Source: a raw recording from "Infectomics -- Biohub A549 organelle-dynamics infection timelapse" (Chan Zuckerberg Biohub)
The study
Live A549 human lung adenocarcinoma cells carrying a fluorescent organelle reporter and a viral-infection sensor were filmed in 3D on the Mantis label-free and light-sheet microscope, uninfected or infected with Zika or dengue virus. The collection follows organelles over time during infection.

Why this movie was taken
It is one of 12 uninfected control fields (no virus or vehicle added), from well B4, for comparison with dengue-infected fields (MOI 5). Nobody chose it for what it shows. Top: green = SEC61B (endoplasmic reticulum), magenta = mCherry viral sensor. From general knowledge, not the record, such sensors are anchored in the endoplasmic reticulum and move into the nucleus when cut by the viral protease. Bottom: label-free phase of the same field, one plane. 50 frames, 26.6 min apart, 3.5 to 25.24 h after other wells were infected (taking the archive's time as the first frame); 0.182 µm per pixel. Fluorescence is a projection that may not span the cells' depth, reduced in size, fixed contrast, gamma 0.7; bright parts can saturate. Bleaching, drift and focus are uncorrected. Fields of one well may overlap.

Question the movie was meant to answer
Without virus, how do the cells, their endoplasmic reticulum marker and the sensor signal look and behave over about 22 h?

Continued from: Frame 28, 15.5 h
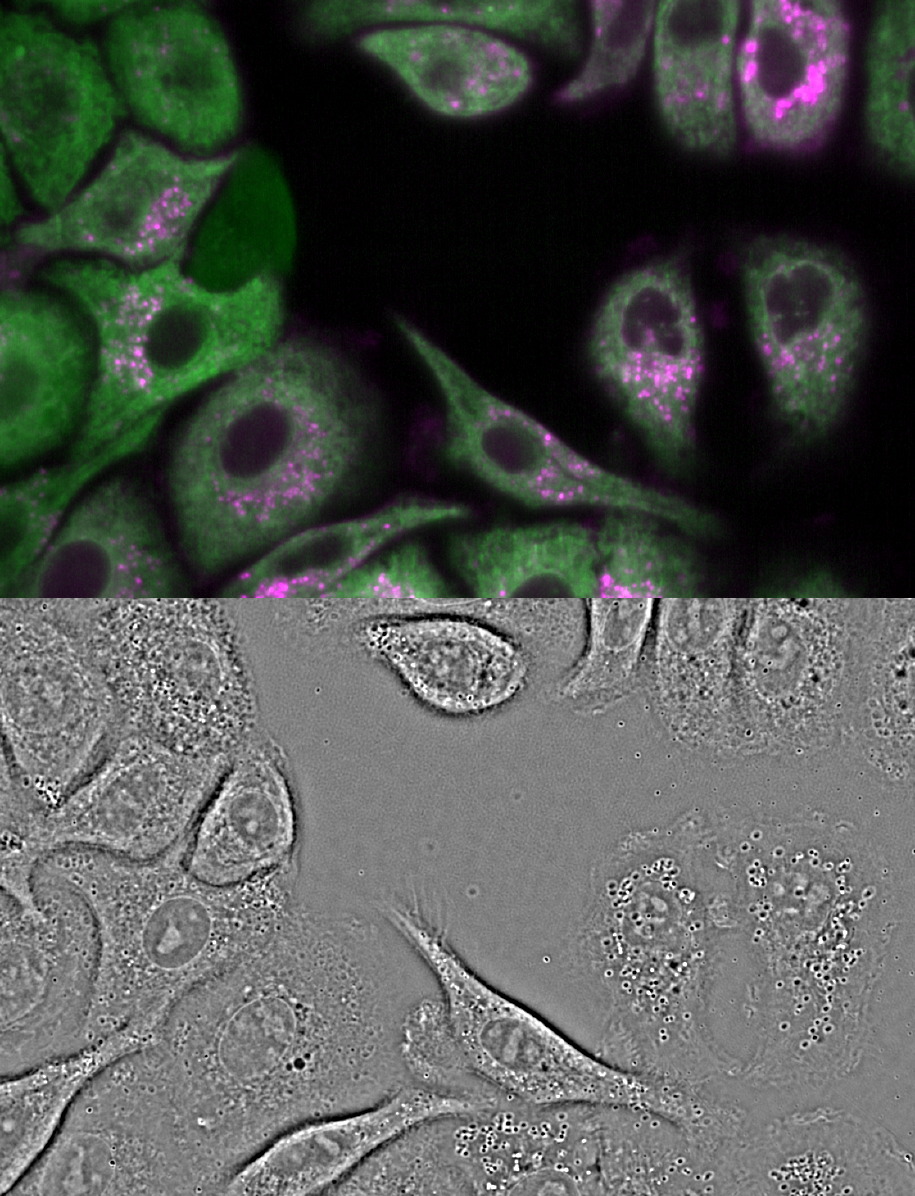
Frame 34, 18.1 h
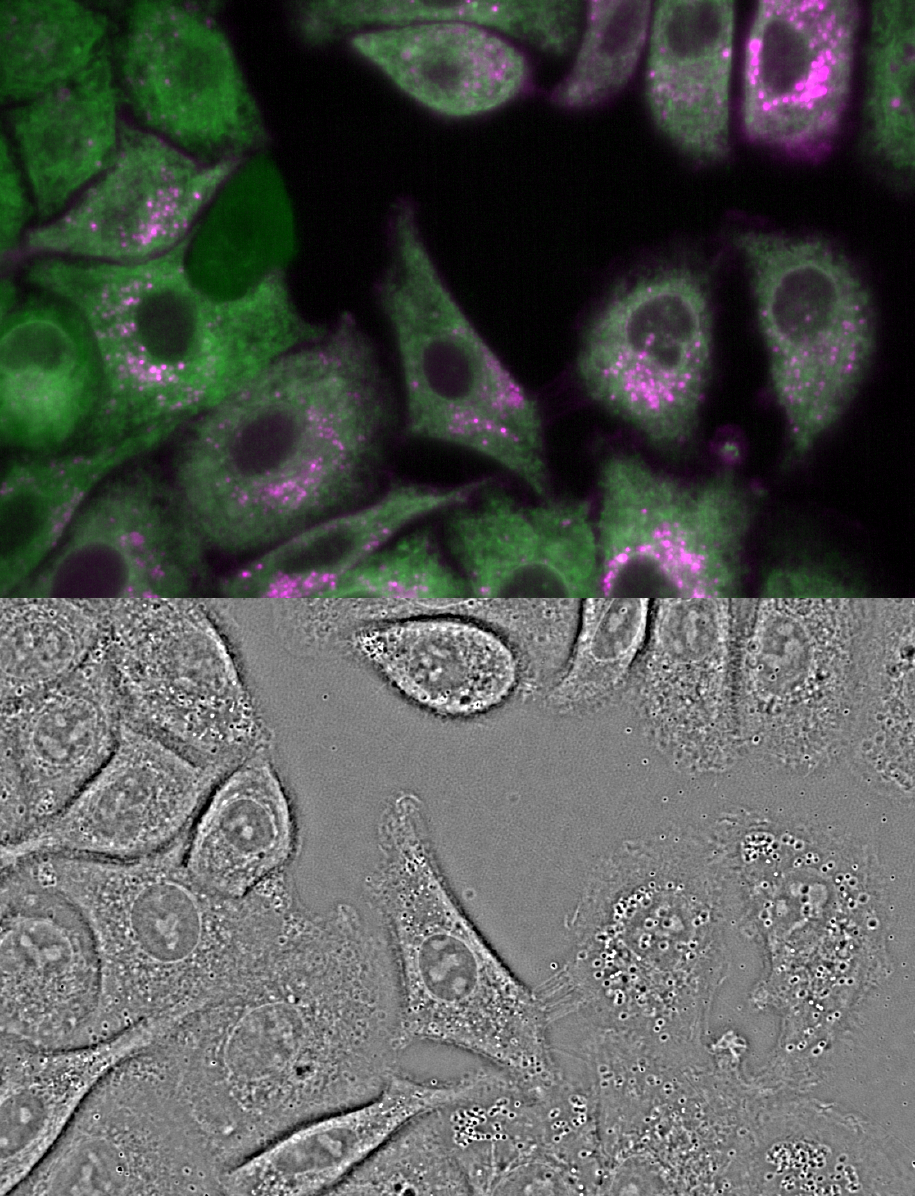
The crowded group divides while the spindle cell reverses its polarity. In the group's upper corner a flat cell rounds by 16.4 h, appears as two rounded cells by 16.8 h, and flattens into two smaller daughters by 17.3 h. This again fits mitosis in under an hour and shows that crowding does not prevent it here. A large cell cut by the field's left edge, with a single oval nucleus until about 15 h, also rounds by 16.8 h and is spread again by 17.3 h, with a sharp SEC61B nuclear rim at 17.7 h. It is probably a daughter too, its sister outside the field, although no furrow is seen.

The spindle cell's upper tip, collapsed at 15.5 h, ruffles and broadens by 16.4 h. The opposite end stays stretched until then, but shortens sharply by 17.3 h. The nucleus follows the renewed front, moving about 17 µm, most of it by 16.8 h, so the cell body now advances, probably through rear release and actomyosin contraction. By 18.1 h the front is narrow again and fibres remain at the rear. Its sensor puncta now lie behind the nucleus, so my link between their position and the migration front was too simple.

The bright-puncta cell below spreads into the vacated space. The earlier daughters' nuclei still lack strong sensor filling.

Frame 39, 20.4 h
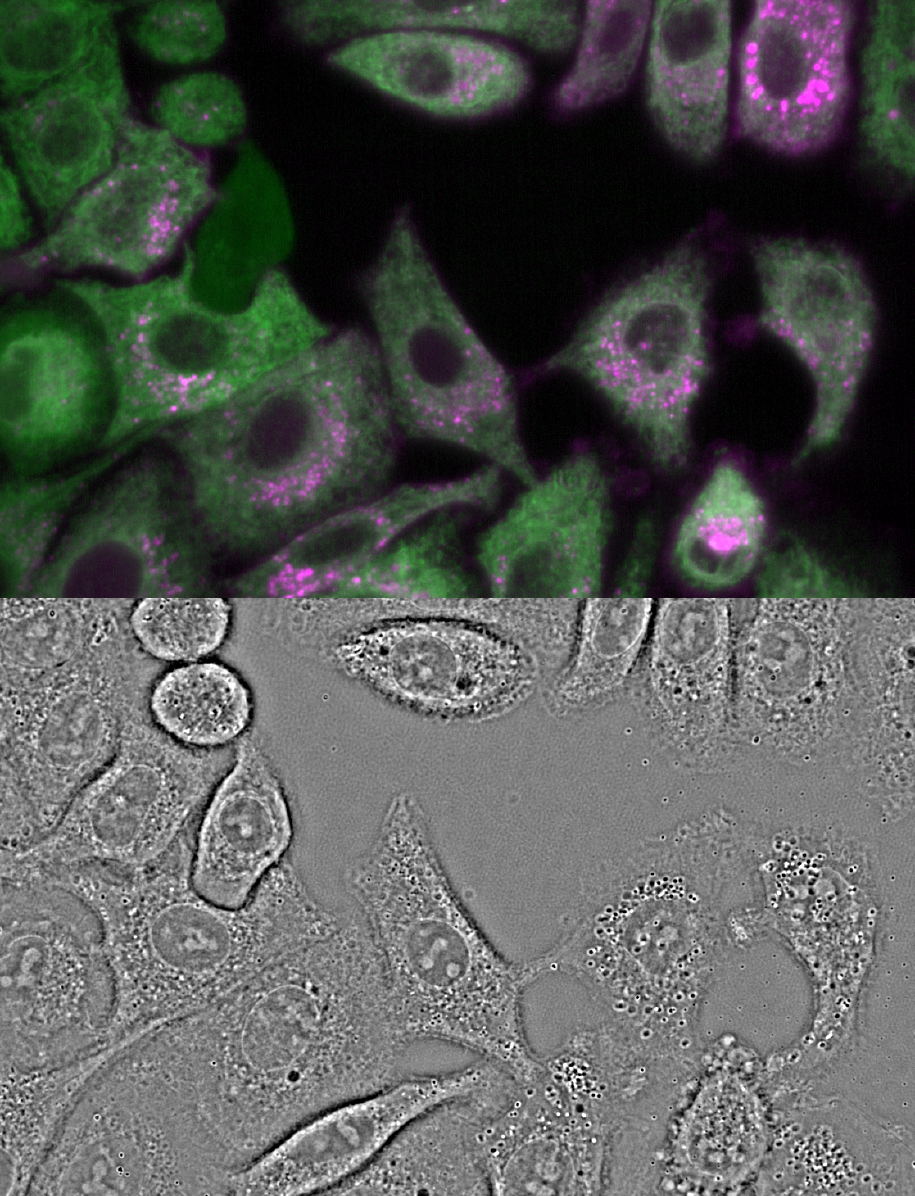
Two more cells round up, and at least one divides. In the crowded upper group, a flat cell is spread at 19.5 h, a sphere at 19.9 h and two touching spheres at 20.4 h, so entry, furrowing and separation take about an hour. The neighbour below, whose SEC61B signal is oddly smooth, stretches toward it, probably pulled by a shared adhesion or filling the freed space.

The bright-puncta cell, flat at 19.0 h, contracts by 19.5 h to a sphere tethered by retraction fibres. By 19.9 h it is angular and already has a small SEC61B-rimmed dark area, probably a reforming nucleus; by 20.4 h it is compact and heavily blebbed, its sensor puncta packed beside that area. The order resembles the first division, so it is most likely a daughter respreading, with its sister outside the field. No furrow is seen, and blebbing also fits a stressed or dying cell.

The first pair's right daughter retracts sharply by 19.5 h, then respreads as a crescent. Its sister tapers into a thin, lasting contact with the spindle cell, whose migration has stalled. No nucleus fills strongly with sensor.

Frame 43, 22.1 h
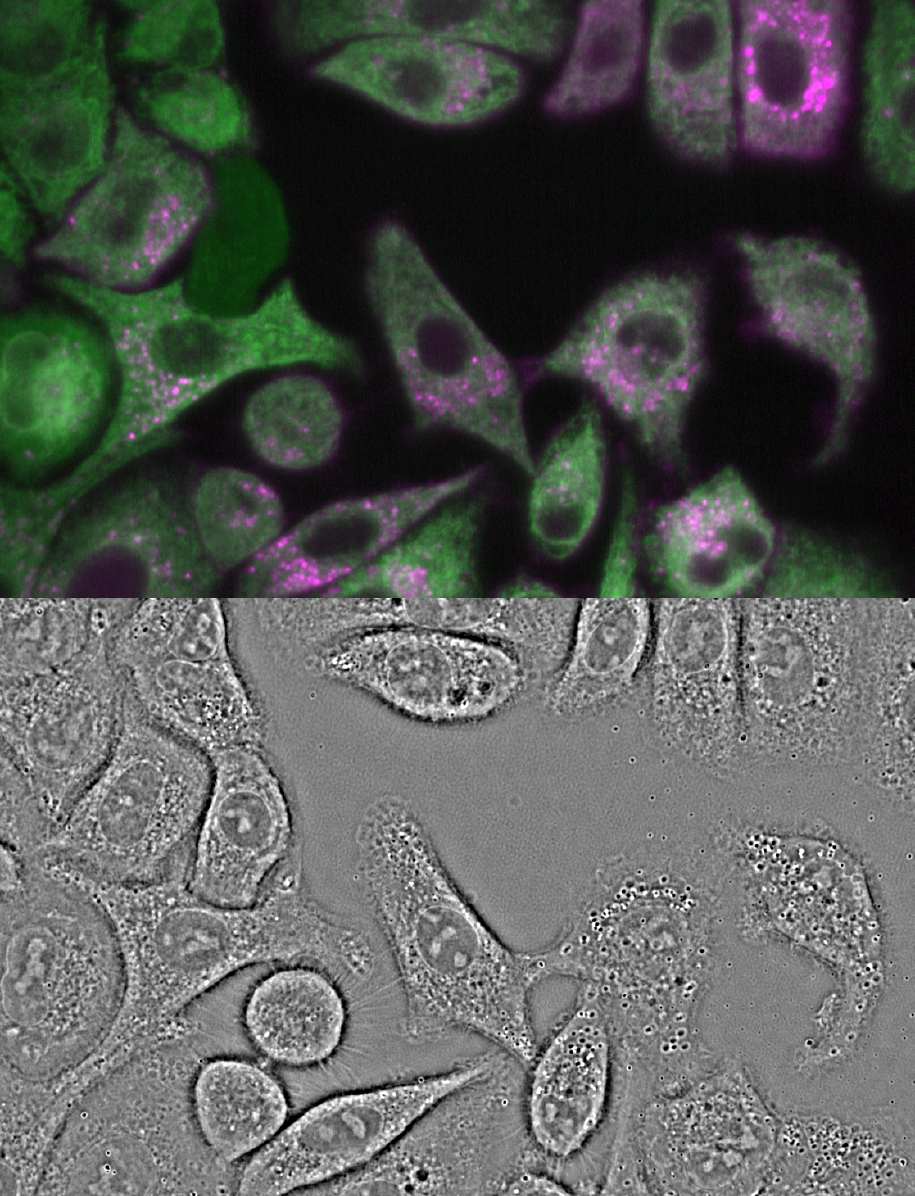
Another crowded cell divides, the one beside the stalled spindle cell. It is still spread at 21.2 h, a thick oval tethered by retraction fibres at 21.7 h, and two spheres by 22.1 h, so final rounding and furrowing take under half an hour. Sensor puncta appear in both daughters. The fibres probably anchor the pair and guide respreading.

Below the spindle cell, the strongly SEC61B-positive, granular cell is flat at 20.8 h and spherical at 21.2 h. By 21.7 h a smaller cell stands there with a SEC61B-rimmed nucleus, and it elongates by 22.1 h. It is probably one daughter, its sister perhaps the rounded cell at the field's lower edge.

The blebbed cell flattens steadily, its puncta disperse and a lobed nucleus emerges. This makes dying unlikely and favours respreading after division, though recovery from transient stress remains possible. The upper pair also respreads into the group. No nucleus fills strongly with sensor.

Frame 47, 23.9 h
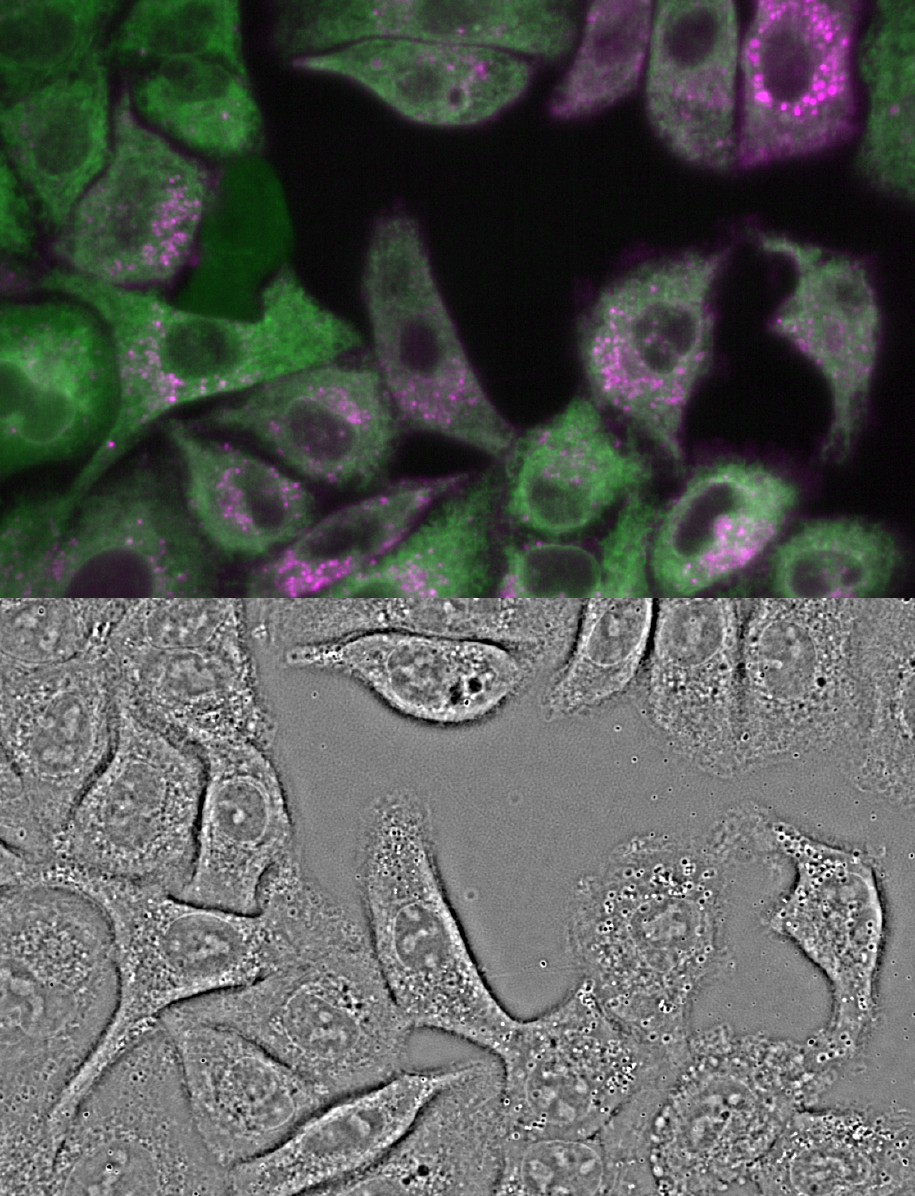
The newest daughters return to interphase. Both spheres beside the spindle cell flatten by 22.6 h, show SEC61B-bounded nuclei and spread into polygons filling the space vacated at mitosis. A small bright spot between them at 22.6-23.0 h may be the midbody. The small daughter below the spindle cell also broadens, and the rounded cell just below it at the field's edge flattens by 22.6 h with a similar SEC61B-rimmed nucleus, which supports the two being sisters.

At the lower right edge another granular cell is a sphere tethered by retraction fibres at 23.0 h; at 23.4 h a smaller cell there holds two small dark areas, rimmed by 23.9 h. This again fits division, with any sister out of view.

In the formerly blebbed cell, the nucleus becomes a deeply notched crescent with sensor puncta packed in its concavity. Nucleus and puncta swing around together, about 150° between 23.0 and 23.9 h. The puncta probably cluster at the centrosome, with microtubule motors turning the assembly; this also supports recovery over death.

The spindle cell's contact with the first left daughter thins to a thread by 23.5 h and is gone by 23.9 h, after which that daughter rounds its margin and ruffles there. No nucleus fills strongly with sensor.

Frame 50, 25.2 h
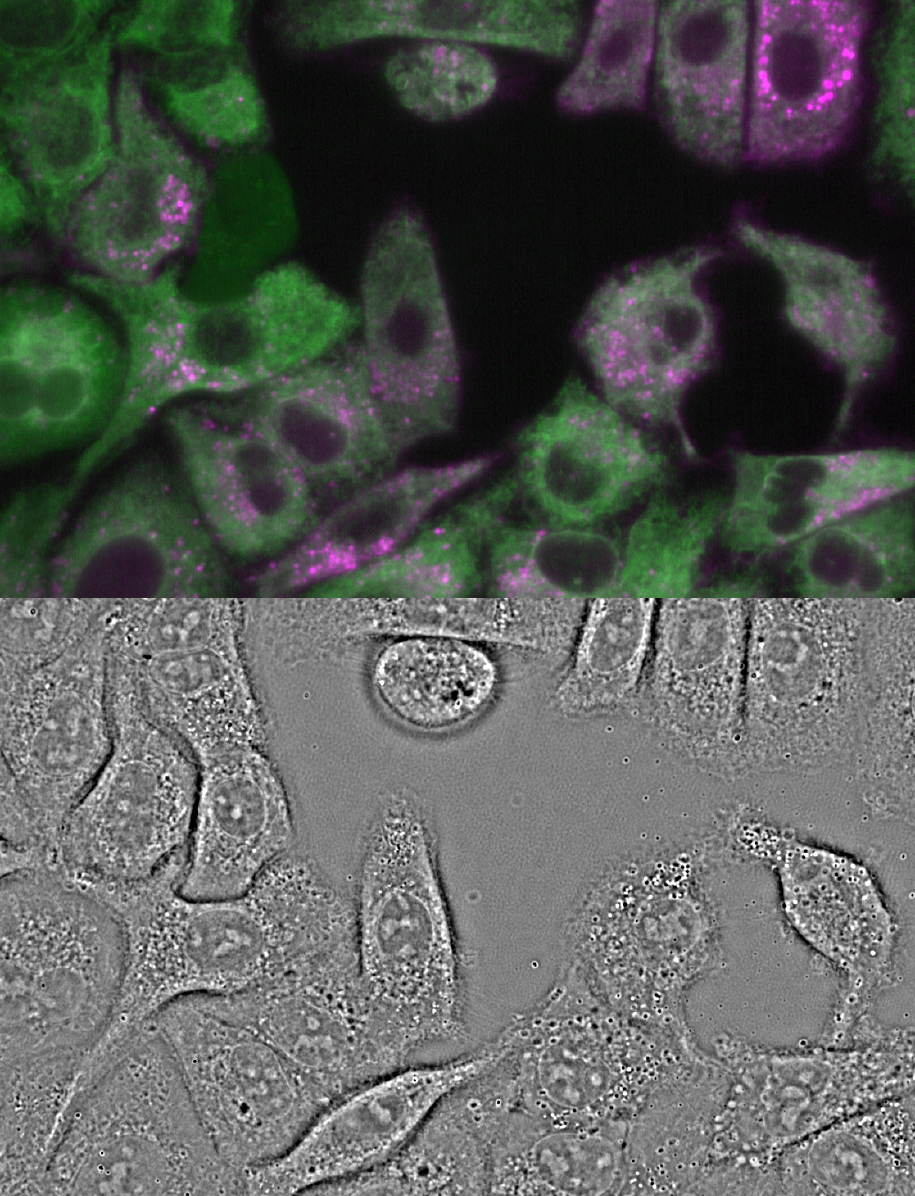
Another cell begins to round and the spindle cell frees its rear as the movie ends. The cell pressed beneath the upper group keeps its pointed tail through 24.8 h, then draws into a smooth oval by 25.2 h. The speed and lack of obvious blebbing favour mitotic entry, but without furrowing seen, detachment or stress remains possible.

The spindle cell holds its neighbour until 24.4 h. Its tail has snapped back by 24.8 h, leaving thin fibres, probably as tension overcame adhesion. The nucleus barely moves, so release has not yet restarted migration. The first right daughter similarly withdraws its inner prong, leaving two main ends.

The formerly blebbed cell elongates as its sensor puncta spread along one side, yet its nucleus stays deeply lobed. Survival is clear, but pressure from the centrosomal organelle cluster or a faulty division could explain the lobing.

No nucleus fills strongly with sensor through 25.2 h: division, migration and puncta regrouping all proceed here without the expected cleavage pattern.

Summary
These uninfected A549 cells grow as a loose epithelial population, alternating between spreading, crawling and dividing, while SEC61B-marked ER is reshaped with each change. One cell leaves its group by 5.3 h, repolarises repeatedly, becomes a spindle by 14.1 h, reverses direction around 16.4 h and frees its tail by 24.8 h. Competing protrusions and adhesions probably set these changes.

At least four cells visibly divide, with paired cells first seen at about 10.2, 16.8, 20.4 and 22.1 h. Four more round up and respread, most of them at the field's edges (rounded at about 16.8, 19.5, 21.2 and 23.0 h), and probably divide too. Rounding and separation usually take about an hour or less. The first daughters show SEC61B-bounded nuclei by 11.0 h, then spread with inherited sensor puncta and granules, one receiving far more bright puncta than the other. Later daughters fill space vacated at mitosis, so the field becomes more crowded. A cell blebbed at 20.4 h, probably just divided, survives as a spread cell with a lobed nucleus. Another cell is rounding at 25.2 h, outcome unseen.

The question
The movie answers this partly. Without virus, cells remain motile and proliferative, with no clear death in view. SEC61B stays mainly cytoplasmic and excluded from most nuclei, apart from one persistently smooth, diffuse cell. It compacts in mitosis (9.7, 20.4 h) and re-forms around nuclei (11.0, 22.6 h). Its brightness falls by about half, in this field and to a varying degree in others of the plate, so bleaching or declining expression is likelier than a response of particular cells. The sensor stays largely in puncta that regroup, with weak haze over some nuclei but no strong nuclear filling, even after division. In the migrating cell the nuclear haze is about 60% of the cytoplasmic signal at the start and does not climb. In the upper right group the sensor rises by about a third while SEC61B halves, which exaggerates the colour shift there; the brightest cell's nucleus stays darker than its cytoplasm. A dengue-infected field filmed the same way shows many nuclei filled brightly by about 14 h, so cleavage would have been visible here. Cells lacking the sensor show no comparable puncta, so these are unlikely to be autofluorescence. One field cannot establish frequencies.

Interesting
1. Several nuclei are lobed, and lobing is not only a consequence of the divisions filmed. The first dividing cell already had a crescent nucleus hours before mitosis (6.6 h); one daughter's nucleus stayed lobed and the other became lobed by 14.6 h. The left-edge cell had one oval nucleus until about 15 h and two joined lobes by 22.6 h, after rounding. The recovered blebbed cell is lobed too. Pressure from organelles, a soft envelope or mis-segregation could contribute. The shapes are clear, the cause uncertain. Chromatin and lamin markers with 3D tracking would test it.

2. Sensor puncta gather beside nuclei and sit in the nuclear notch of the first dividing cell and the recovered cell, where puncta and nucleus turn together by about 150° in under an hour (23.0-23.9 h). They may be lysosomes held at the centrosome; in granulocytic HL-60 cells the centrosomal region is often surrounded by the nuclear lobes [PMC516025]. Confidence is moderate for the coupling, low for organelle identity. LysoTracker, a centrosome marker and dynein inhibition would test it.

3. One cell keeps smooth SEC61B signal across its nucleus from 3.5 to 25.2 h, with sensor signal close to background. Its tag may be cleaved or mislocalised, or overlying ER may blur it. A smooth, bright cell of this kind also appears in a well without the sensor, so the sensor is not needed for it. The persistence is clear, the cause a guess. Single z-planes, an independent ER marker and blotting a sorted clone would help.

